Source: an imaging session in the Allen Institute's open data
# In a mouse's upper visual cortex, moving the eye stirs more cells than changing the picture

For an hour, a head-fixed mouse on a running disc watched eight photographs flash on a screen. The excitatory cells of its upper visual cortex hardly stirred. Of 206 cells, about two were clearly active on a typical flash. Replacing one photograph with another, the event the experiment was built around, raised that to two and a half.

The largest bursts came from the mouse itself. When it made a large eye movement, the next flash of the unchanged picture activated more than four cells on average, and sometimes more than a dozen. Many were cells that normally ignored that picture. The legs mattered too: within about a second of the mouse stopping, the usual responses fell to a third. In this patch of cortex, what a photograph evokes depends heavily on where the eye points, whether it has just moved, and whether the animal is running.

## The circuit and the experiment

The cells lay 175 micrometres deep in primary visual cortex, in layer 2/3. Excitatory cells here combine input from layer 4 with input from their neighbours and from other areas, and send the result to higher visual cortex. Each has a receptive field, a small region of the retina's view to which it responds, so every eye movement hands it a different piece of the scene. Local inhibitory cells hold its firing low.

The mouse was a 118-day-old male whose excitatory cells made the calcium indicator GCaMP6f. One plane was imaged 31 times a second. Below, a cell is "active" when it gives a calcium transient, a sharp rise in fluorescence well above the noise, within half a second of a flash. Transients probably mark bursts of spikes, so counts of active cells understate firing.

In this Allen Institute protocol, mice learn to lick for water when a picture changes. This session was a passive replay without reward. It used a second set of pictures, not the training set, which the mouse had met in three earlier sessions. Each flash lasted a quarter of a second and was followed by half a second of grey. A picture repeated about a dozen times before another took over. There were 355 such switches, and 186 flashes were left out. Five minutes of grey screen came before and after, and ten showings of a 30-second film ended the session.

The mouse ran for 67% of the picture hour, typically at 37 cm/s, with frequent stops. It also made 457 saccades, the quick jumps of the eye, with a median size of roughly 7 degrees. All angles here are estimated from the typical size of a mouse eye. Large saccades followed a routine: the eye jumped to one side about a second after the mouse halted, and jumped back, often overshooting, as it set off again.

## A few cells stand for each picture

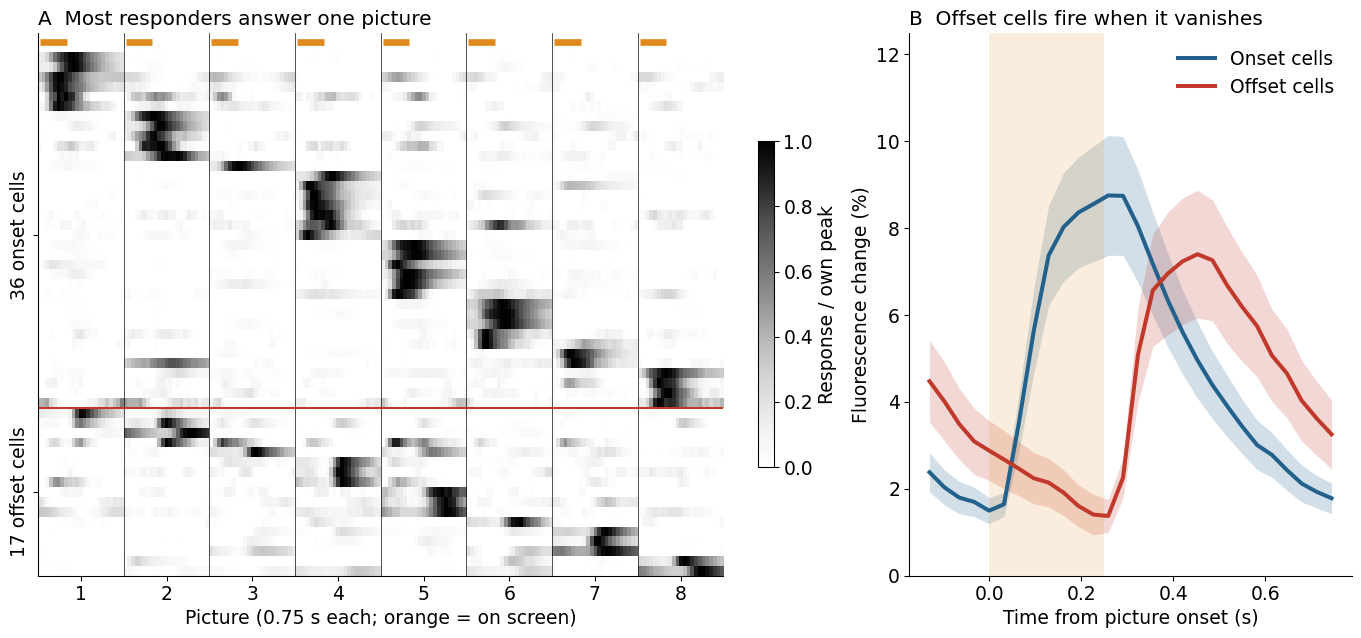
Fifty-three cells (26%) responded consistently to at least one picture, with a mean fluorescence rise above 2%. I call these the regular cells. Another 43 responded more faintly. Each picture had between 4 and 13 regular cells, and 42 of the 53 answered only one picture (panel A). Even for its own picture, the median regular cell gave a clear transient on only 11% of flashes. The most dependable did so on 69%. About twenty cells produced half of all the transients in the hour.

This thin activity was informative. A linear read-out of the cells' fluorescence, tested on stretches it had not been trained on, named the picture on 87% of single flashes, where chance is 12.5%. The 53 regular cells alone did equally well.

Repetition had a modest effect. During running, cells that answered a picture's arrival gave 27% more on its first flash than on later ones, and had settled by the second. A skipped flash restored nearly as much, 21%. A short rest thus does most of what a switch does, which suggests quickly recovering adaptation and requires no special change detector.

Sparse coding is expected in this layer, and in this task familiar pictures evoke less activity and more selective responses than novel ones (Garrett and colleagues, eLife, 2020). The likely cause is that strong inhibition lets only the best-matched cells reach threshold.

## A third of the regular cells signal that a picture has gone

Thirty-six regular cells responded while their picture was on, reaching half their peak a median of about 90 ms after it appeared. The other 17 waited until it vanished (panel B). Thirteen of these reached half their peak 40 to 125 ms after the screen returned to grey. Four took 175 to 195 ms.

These offset cells were no general "screen is blank" signal. Their second-best picture evoked only about a quarter of their best response, although they were more likely than onset cells to answer several pictures. When a flash was left out their response disappeared, so it follows a real picture and does not anticipate the next. Unlike onset cells, they showed no boost after a switch.

The grey gap therefore holds a second, delayed report of which picture was shown. A simple explanation is that removing a dark patch brightens that spot of the retina, so a picture's disappearance acts like a brief view of its negative. Rebound from picture-specific inhibition could also contribute, especially in the slowest four cells. With only one flash duration, these cannot be told apart.

## A saccade makes the next flash stronger than a switch does

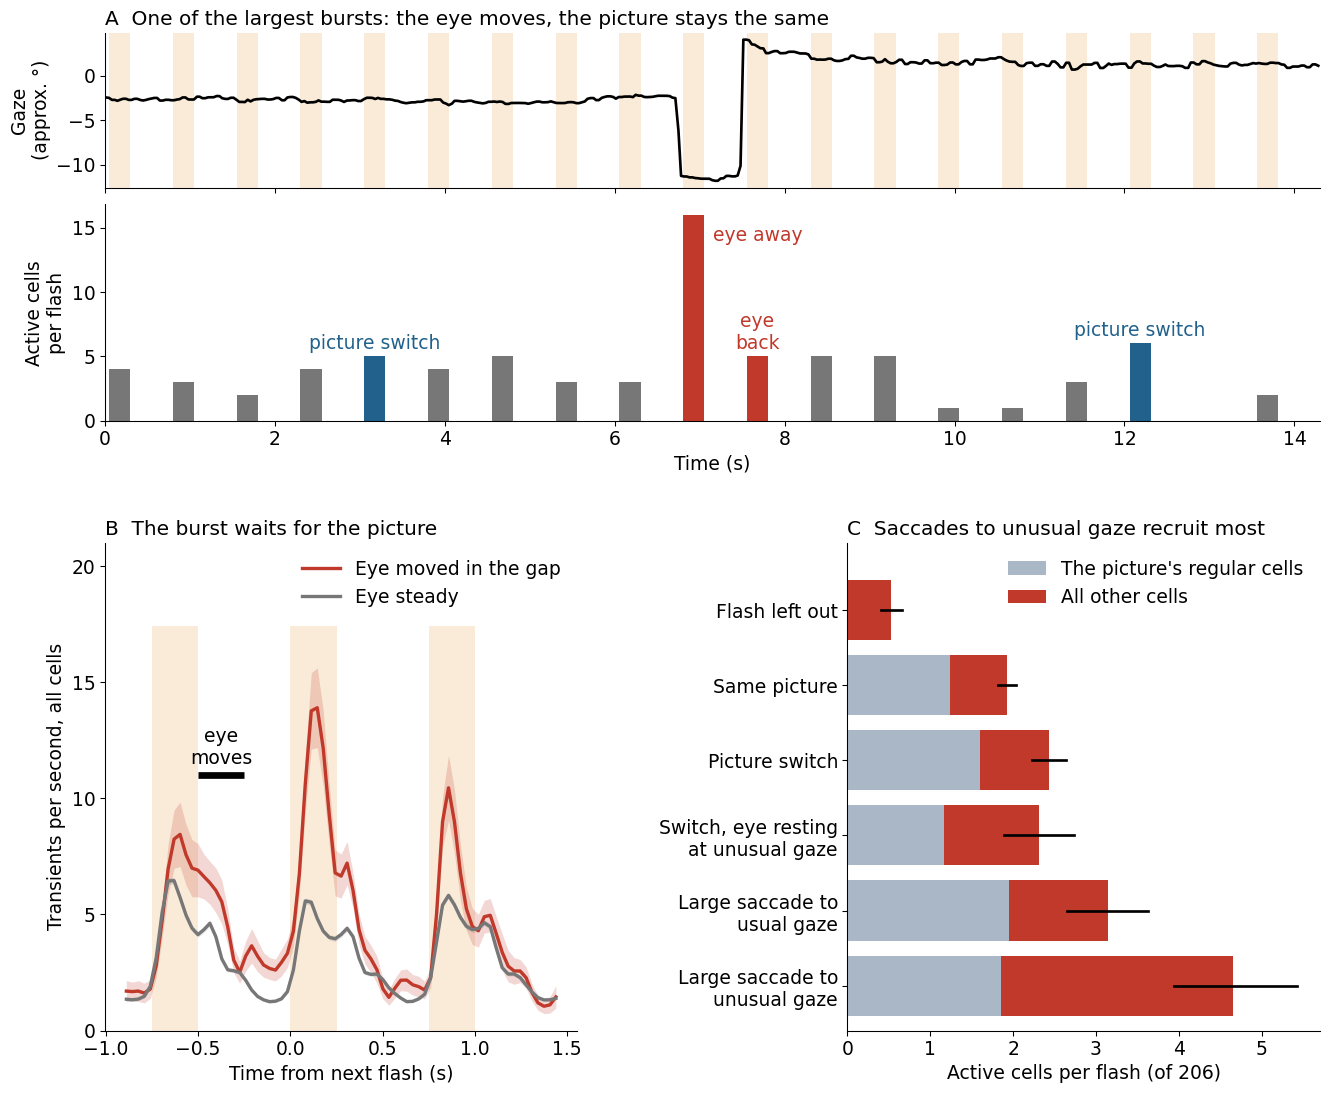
With the eye steady, a repeated picture activated about 2 cells and a switch about 2.5. When a large saccade, above roughly 7.5 degrees, fell in the preceding grey gap, a repeated picture activated 4.3 cells (95% interval 3.7 to 4.9, from about a hundred flashes). Smaller saccades gave 3.0. Panel A shows one of the strongest cases. Of the 31 flashes that activated ten or more cells, 24 came during or just after a saccade, although only 18% of all flashes did. Just three of the 31 were switches.

Most of the extra activity waited for the picture (panel B). When the eye moved early in the gap, the population added only 0.3 transients in the next quarter second. It added about 1.5 in the first quarter second of the following flash. The burst is therefore mainly a visual response, and the retina need not see the picture sweep past to produce it.

Saccades come with starts, stops and changes in pupil size, but these did not account for the effect. After allowing for speed, acceleration, pupil size, gaze position, brain motion and time in the session, a large saccade still added 1.7 cells and a switch added 0.4. The contrast was sharpest when the mouse stood still throughout: 0.9 cells for a repeat, 1.1 for a switch and 3.8 after a saccade. Saccades raised the count for all eight pictures and in each third of the hour.

Part of the effect is probably not visual. On the long grey screens, saccades raised the number of active cells from about 0.7 to 1.3 per half second. The flash before a saccade was also slightly enhanced, by 0.4 cells. Other work shows that mouse visual cortex receives a non-visual saccade signal from the pulvinar, a nucleus of the thalamus (Miura and Scanziani, Nature, 2022). Such an input could prime the cells, though here the edges of the screen also moved across the retina.

## Where the eye lands shapes which cells join in

On 73% of flashes the eye rested within a band about 6 degrees wide. Large saccades that landed inside this usual band were followed by 3.2 active cells. Nearly all of these came with running, when a switch did almost as well, at 2.8. Saccades of similar size that landed outside the band, on either side, were followed by 4.7 (panel C above).

The difference came from cells outside the picture's regular group. These outsiders contributed 0.7 cells to an ordinary flash, 1.2 after a saccade to the usual gaze, and 2.8 after a saccade to an unusual one. They were not random recruits. Among cells that were regular for no picture, two bursts following saccades in the same direction shared three to eight times as many cells when the picture was the same as when it differed. Bursts after opposite saccades shared few cells, even for the same picture.

The recruits faded quickly. When the eye jumped away and stayed there, the count fell from 3.6 cells to 2.2 and then 1.5 over three flashes, with the mouse mostly standing.

Small differences in gaze mattered as well. During steady running, 17 of the 53 regular cells changed their response with eye position, about half favouring each side. In these cells, a shift of about 4 degrees changed the response about twofold at the median. A "cell for picture five" is thus better understood as a cell for some feature that picture five usually places in its receptive field.

Receptive fields can explain why a shifted picture activates different cells, but an unusual view was not enough to make a burst. When the picture switched while the eye was already resting outside the band, a fresh image fell in an unaccustomed place on the retina. Yet those 64 switches activated only 2.3 cells on average (panel C above). At the same gaze positions and in the same running state, an unchanged picture just after a large saccade activated 3.9.

The largest bursts therefore seem to need both a recent movement and an unusual view. My guess is that a saccade briefly raises the cells' gain, and that this counts most at synapses that have not habituated to the pictures as they usually fall on the retina. Moving the picture while the eye stayed still would test this.

## Standing still removes most of the picture signal

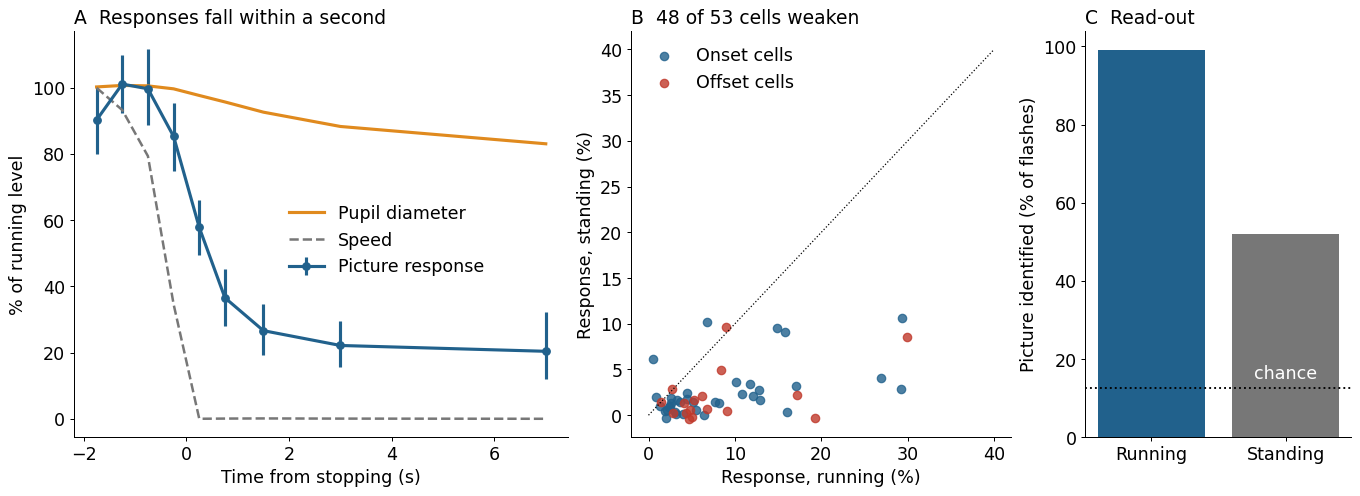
With gaze in the usual band, the regular cells responded 3.6 times as strongly during running as during standing. Forty-eight of the 53 were weaker at rest, and 39 lost more than half their response. The read-out named the picture on 99% of running flashes but only 52% of standing ones. Training it on standing flashes alone did not rescue it.

The effect resembled a switch more than a speedometer. Responses were nearly constant from 10 cm/s to beyond 40 cm/s. After a stop, with gaze still in the usual band, they fell to 58% of the running level in the first half second, 36% in the next, and 26% in the second after that. The pupil shrank more slowly, and still had 96% of its diameter when responses were down to 36%. At matched pupil size, running responses remained 2.6 times larger. The pupil lags the brain's state, however, so a fast change in arousal remains possible.

Running did not simply excite the cells. On the grey screen, the population gave no more transients during running than at rest. Loss of focus is an unlikely cause, since the cells' resting brightness differed by about 1% or less between states. The eyelids narrowed at rest, but the difference was still 2.8-fold with the eye wide open. The size of the effect does depend on which cells are counted. Responses chosen for being clear at rest grew 2.6-fold with running. Transients across all 206 cells rose 1.8-fold during pictures and only 1.3-fold during the film.

Running is well known to amplify visual responses. One imaging study with gratings found about a 1.7-fold rise in excitatory cells (Pakan and colleagues, eLife, 2016). A common account is that running recruits VIP interneurons, which silence other inhibitory cells, but that study found that all three major inhibitory classes became more active with running during vision. Whatever the source, a plausible reason for the large effect here is that these much-repeated pictures leave cells barely at threshold, where a small loss of drive abolishes a burst.

## Many cells that ignore the pictures answer the film

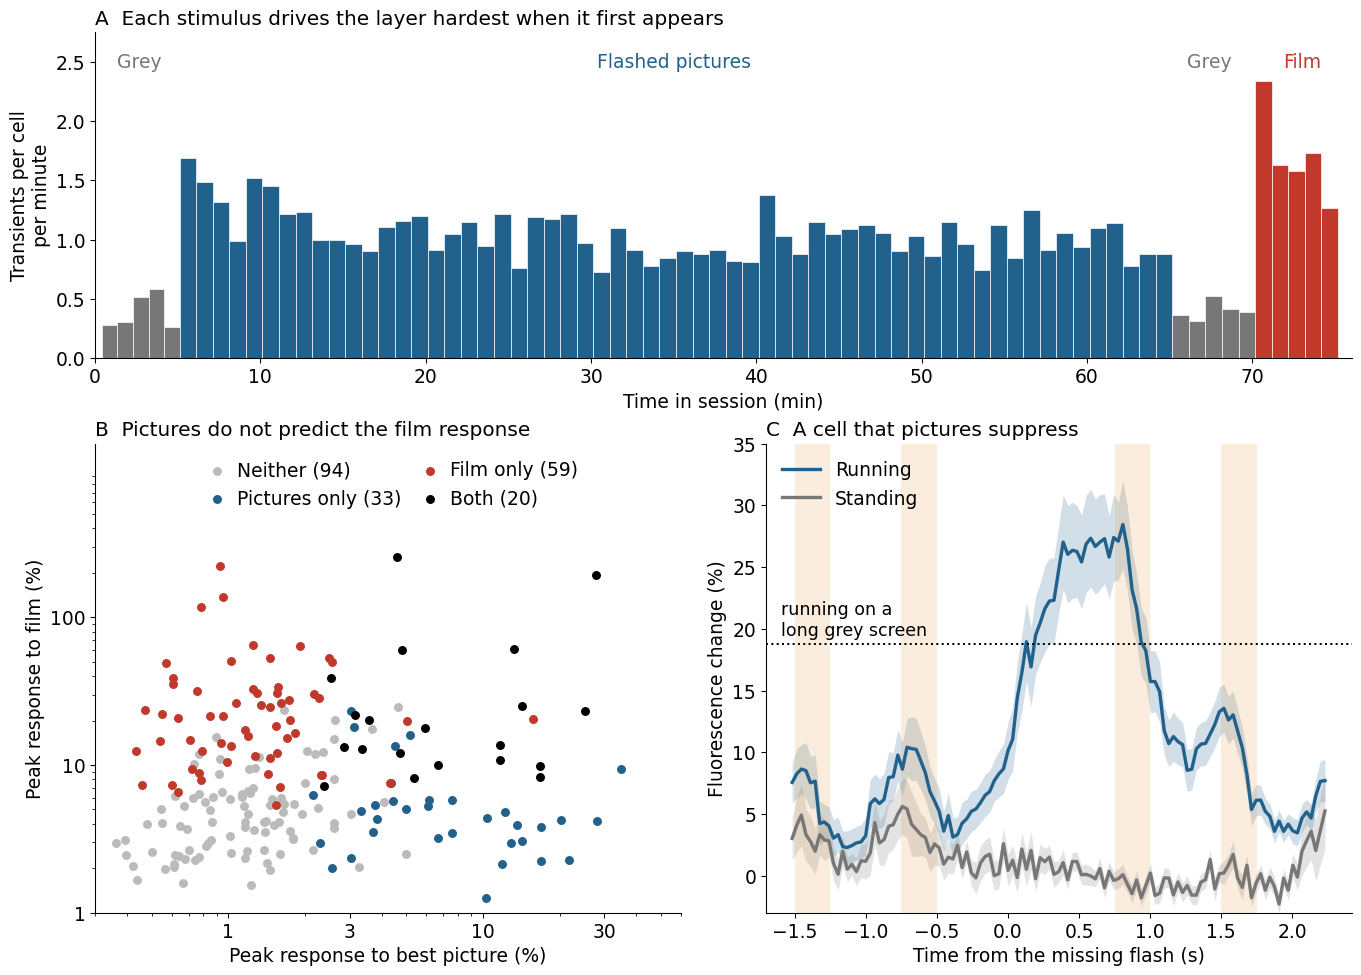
The average cell gave 0.4 transients a minute on grey, 1.0 during the pictures and 1.7 during the film. The film's increase came from the 153 cells that were regular for no picture. Their rate rose from 0.45 to 1.7 a minute, matching that of the regular cells during the film.

Seventy-nine cells (38%) followed the film clearly from one showing to the next, and at least as many again did so faintly. The clear followers made up 38% of the regular picture cells and 39% of the rest, so a response to the pictures said nothing about a response to the film (panel B). Sixteen cells had an average film peak larger than any cell's average picture response. Most likely the film's motion and its hundreds of frames simply offer more chances to match a narrowly tuned cell.

Both stimuli were most effective when they first appeared (panel A). The first flash of the session activated 9 cells, and the average cell's rate fell from 1.4 transients a minute in the first five minutes to 0.9 in the last five. The film's opening, after five minutes of grey, activated 24 cells within half a second, against 2 to 12 when it looped back to the start. Its first showing drew 299 transients and its tenth drew 127, although the mouse ran more in the later showings. The strong film response argues that the decline during the pictures was not a fading signal. Habituation is the likeliest cause, although the pupil also widened by a third over the hour, so the mouse's state may have drifted.

Ninety-four cells (46%) responded clearly to neither stimulus. If faint responses count, only about one in ten answered nothing shown. Some of this silence probably reflects poor visibility. The imaged field was unevenly bright, and the brightest third of the cells were twice as likely as the dimmest third to respond clearly, whether to the pictures or to the film.

## A few cells prefer an empty screen

A missing flash drew almost nothing from the population: about half an active cell, near the level on a long grey screen. When the flashes ended for good, the next four expected beats drew no more than that. These cells showed no broad signal of a broken rhythm.

Three cells were clear exceptions. Their fluorescence climbed during each grey gap, fell after a picture arrived, and went on to a higher level when a flash was left out. The strongest (panel C above) needed both running and a blank screen. On grey it gave 30 transients a minute while the mouse ran and about 2 while it stood. During running, flashed pictures cut its rate to 14, and the continuous film cut it to about 2.

Its response to a missing flash could pass for a prediction error. Release from visual suppression is simpler, because the cell also fired through minutes of grey when no flash was due. Its signal did overshoot that grey-screen level, 27% against 19%, which leaves room for rebound or expectation. VIP interneurons show similar ramps with familiar pictures (Garrett and colleagues, 2020), so this cell may share their input or be disinhibited by them.

Five other cells were more active on long grey screens than during pictures but had the opposite relation to movement, firing mainly when the mouse stood. Even a blank screen is represented by different cells in the two states.

## How far this goes

This is one plane in one mouse on one day. Inhibitory cells and thalamic inputs were not recorded, and receptive fields were not mapped, so every mechanism above is an inference. Switches earned nothing here and may count for more when a mouse is working for water. The mouse chose its own eye movements and stops, and the two were closely linked. Glow from surrounding nerve fibres contributed to each cell's signal, but the saccade effect survived a stricter removal of it, at 3.8 cells against 1.9.

The session does show that a fixed stimulus on the screen is far from a fixed stimulus for these cells. A small, picture-specific group carried the message while the mouse ran with a steady gaze. That group went largely quiet when the mouse stopped, and a single eye movement could briefly call up another.

